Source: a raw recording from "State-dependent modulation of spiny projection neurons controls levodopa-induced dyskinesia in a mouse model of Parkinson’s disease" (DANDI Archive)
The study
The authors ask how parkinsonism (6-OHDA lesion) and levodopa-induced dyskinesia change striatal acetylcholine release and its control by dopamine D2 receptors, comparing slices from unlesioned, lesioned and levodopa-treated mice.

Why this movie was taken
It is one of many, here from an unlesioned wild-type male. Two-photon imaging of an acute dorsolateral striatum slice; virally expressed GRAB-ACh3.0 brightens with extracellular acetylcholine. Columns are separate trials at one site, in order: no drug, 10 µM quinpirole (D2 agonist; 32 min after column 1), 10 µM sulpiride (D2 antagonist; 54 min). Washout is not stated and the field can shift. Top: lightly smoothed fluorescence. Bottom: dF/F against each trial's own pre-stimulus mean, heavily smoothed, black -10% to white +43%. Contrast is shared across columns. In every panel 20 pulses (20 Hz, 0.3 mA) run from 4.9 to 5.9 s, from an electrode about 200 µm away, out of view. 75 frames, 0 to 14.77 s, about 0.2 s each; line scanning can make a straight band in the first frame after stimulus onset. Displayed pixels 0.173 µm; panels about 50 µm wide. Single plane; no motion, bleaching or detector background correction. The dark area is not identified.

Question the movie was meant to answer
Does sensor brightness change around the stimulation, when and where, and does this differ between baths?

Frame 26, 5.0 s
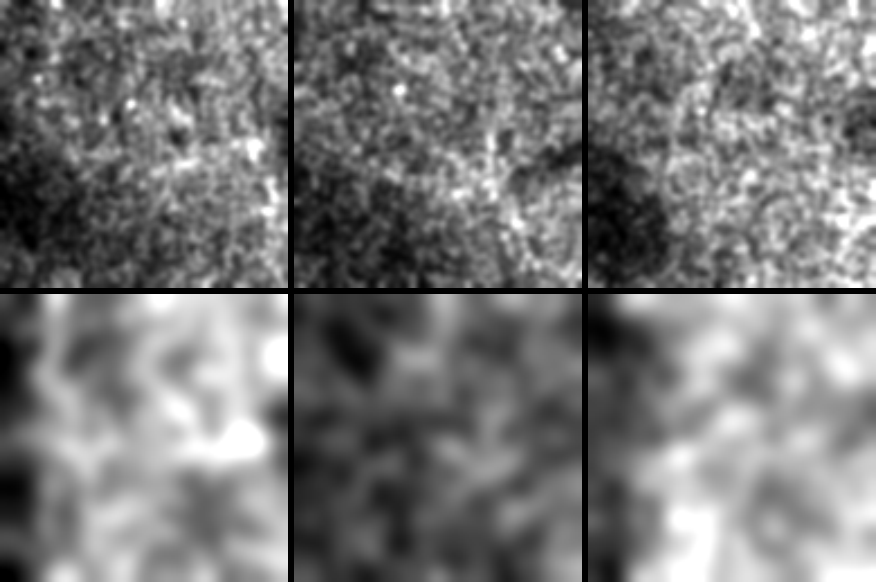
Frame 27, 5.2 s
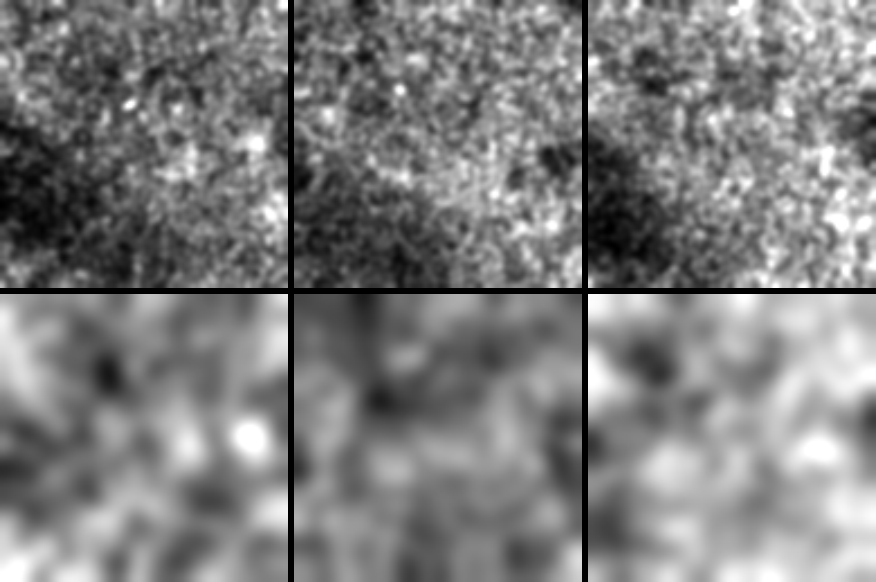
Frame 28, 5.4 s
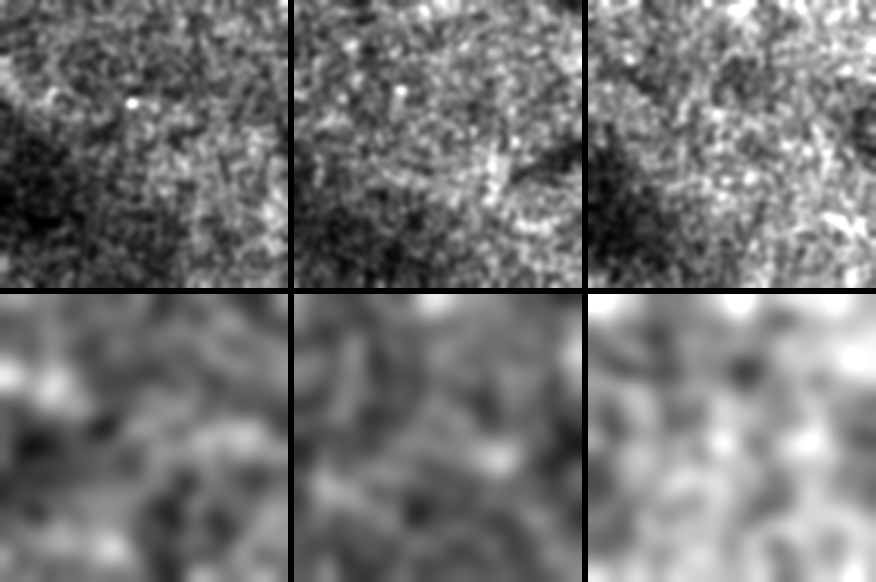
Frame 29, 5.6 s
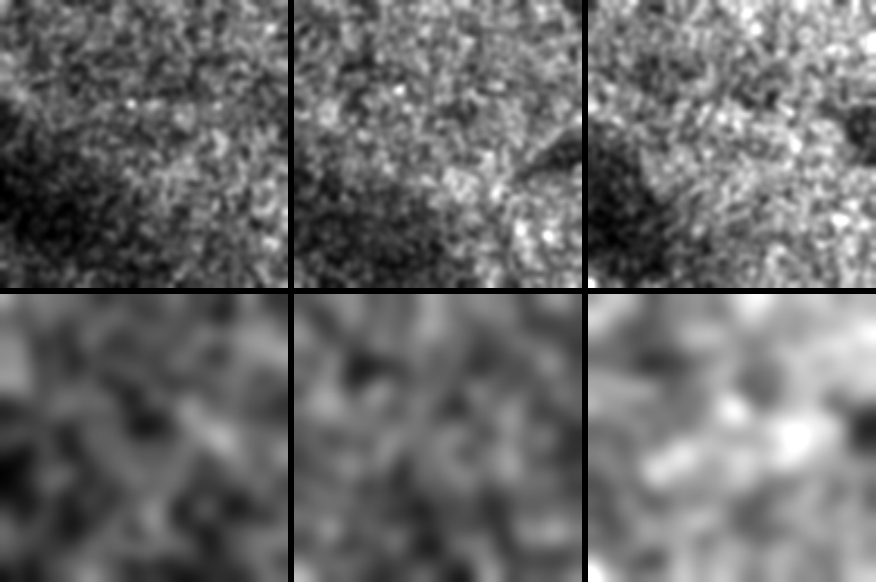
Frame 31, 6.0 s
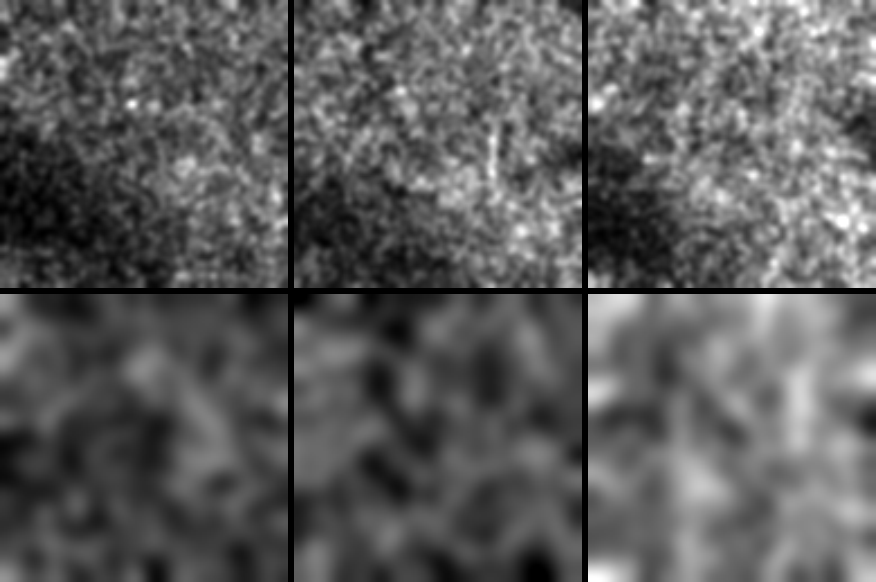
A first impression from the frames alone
Without drug, acetylcholine signal collapses during the train and ends below the D2-agonist level. Frames: drug-free dF/F starts near 26% (away from the edge scanned before the first pulse). It then falls to about 19, 13 and 7% while pulses continue, crosses below quinpirole's 10% at 5.6 s and reaches about 1% at 6.6 s, when quinpirole is still near 4%. The fall is faster than the post-train decay of the same sensor under sulpiride. Knowledge: dopamine acting on D2 receptors restrains cholinergic terminals. Inference: release per pulse nearly stops after the first few pulses. If D2 activation alone set the level, drug-free should approach quinpirole's level, not undershoot it. A second activity-dependent process is probably needed, such as vesicle depletion, muscarinic autoreceptors or axonal conduction failure, or else locally released dopamine reaches a stronger effect than the bath agonist. Notes report the same crossing in another unlesioned slice.

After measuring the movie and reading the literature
Acetylcholine release collapses mid-train without drug
In two of two normal mouse striatal slices the acetylcholine signal started strong but collapsed while electrical pulses were still arriving, ending slightly and briefly below the level seen with a D2-receptor-activating drug, and this collapse was much weaker when D2 receptors were blocked and in three of three dopamine-lesioned slices.

Cholinergic interneurons carry D2 receptors, and dopamine acting there restrains acetylcholine release. The question here is how much of that brake is on at rest and how much is switched on by stimulation. Dopamine was not measured and muscarinic receptors were not blocked, so mechanism is inference throughout.

The observation holds. Without drug the signal starts at 23% and falls to 6% by the last train frame while 20 Hz pulses continue. Quinpirole starts low, peaks one frame later at 15% and declines less, so the curves cross at 5.4-5.6 s. The late-to-early ratio is 0.31 without drug against 0.79 in quinpirole and 0.86 in sulpiride. The undershoot is only 2-3% dF/F. It survives registration, raw units, a proxy background, a central circle and four baselines, so display processing did not make it. It is brief: drug-free fluorescence later climbs above quinpirole. One trial per bath leaves trial-to-trial variation untested.

The crossing occurs in two of two unlesioned burst slices and none of three lesioned ones. The second unlesioned field moved, and its undershoot is uneven: without registration the 2-s interval includes zero, with it barely excludes zero.

The first reader's extra processes fare poorly as the main cause of the collapse. Under sulpiride the first stimulated frame equals the drug-free one in both unlesioned slices, yet the signal is then sustained; the baths separate from the second frame. Depletion or conduction failure should follow equal early release in either bath. The simplest account is that the train releases dopamine, which shuts release down after 0.2-0.4 s. Limits: lesioned and sulpiride signals also sag, one lesioned no-drug ratio (0.54) overlaps unlesioned quinpirole (0.50), sulpiride always came last, and a sensor ceiling could help equalise first frames. 'Nearly stops' depends on the assumed sensor off-rate.

Why the drug-free signal dips below quinpirole is unresolved: low initial release with less depression, loss of tonic acetylcholine, receptor desensitisation, and time or single-trial variation all remain.

The paper measures areas and reads sulpiride's effect as basal tone. Area hides the crossing: over 2 s no drug and quinpirole nearly match in both slices. Fig. S1, unseen, may show the traces. These two burst slices suggest a largely phasic brake, but in the single-pulse movie sulpiride enlarged the first frame fourfold, which speaks for tone there. The nearest known work, PMC12187130, found sulpiride-sensitive pauses only after multi-spike bursts and no rescue by quinpirole. I rate this a new case of a known kind. Decisive tests: 1-20 pulses with a dopamine sensor, muscarinic block, sulpiride first, repeated trials.

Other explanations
For the collapse. Vesicle depletion, conduction failure or muscarinic autoreceptors as main cause (about 15%): sulpiride starts equally high yet sustains in 2 of 2 unlesioned slices, and lesioned no-drug slices sustain. A joint role is not excluded; muscarinic block was not available. Fixed drug order and slice drift (about 10%): sulpiride always came last, 54 and 31 min after column 1. The remaining about 5% is motion, focus, bleaching, saturation or background.

For the undershoot (about 40% to the best explanation). Baseline normalisation (about 20%): pre-stimulus global SD is 1.15% with no drug and 0.43% in quinpirole in main, 0.87 and 0.58 in the second slice, compatible with more tonic acetylcholine; against, no drug does not clearly fall below its own baseline. D2 desensitisation or incomplete effect in quinpirole (about 20%): fits the residual release, but not tested. Time, order and drift, or single-trial variation (about 20%): columns were 32 and 10 min apart.

Slow sensor off-rate alone cannot explain a difference between baths but limits how fast a shutdown can be resolved.

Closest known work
Nearest: PMC12187130 (opened, passages): in DLS slices sulpiride shortens cholinergic interneuron pauses only after 4-spike bursts, and quinpirole up to 10 µM fails to restore the lost pause in dyskinetic mice. Same: an activity-dependent endogenous D2 effect that a bath agonist does not mimic. Differs: cell firing after thalamic input, not extracellular acetylcholine in a train. Left as new: the time course of the signal inside the train and the crossing in 2 of 2 slices.

PMC12674127 (opened, passages; source): same recordings and drugs, total areas only.
PMC10511323 (opened, passages): evoked dopamine reduces cholinergic firing in slices, lost in Drd2 knockout. Same mechanism, no within-train release.
PMC9363114 (opened, passages): D2 receptors set the duration of acetylcholine dips in vivo; reviews D2-dependent pauses in slices.
PMC13449880 (opened, passages): evoked acetylcholine and dopamine in striatal slices; about acetylcholinesterase, no D2 within-train test found.
PMC11578179 (opened, passages): M4 transmission after dopamine loss with D2 blocked.
PMC5122907 (abstract only): frequency dependence of nicotinic drive to dopamine D2-GIRK transmission.

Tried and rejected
Motion or refocus: registration and image correlation. Smoothing, region or baseline choice: raw-scaled top row, central circle, registered field, bottom row and four baselines. Background offset: proxy and raw dF. Chance in the field: pre-stimulus windows and block bootstrap; between-trial chance cannot be tested with one trial per bath. Depletion as main cause: sulpiride and lesion columns. A lasting lower no-drug level: rejected. Uneven result kept: in rec_16137356 without registration both right quadrants show no crossing (+3.4, +1.6) and the 2-s interval includes zero (-4.3 to 0.5). Pulse-by-pulse release from line timing: too noisy. Post-train decay fits: unstable, so the claim that the fall is faster than sulpiride's decay was not established. Ten literature searches found no report of the crossing; closed-access and older radiolabel work was not covered.

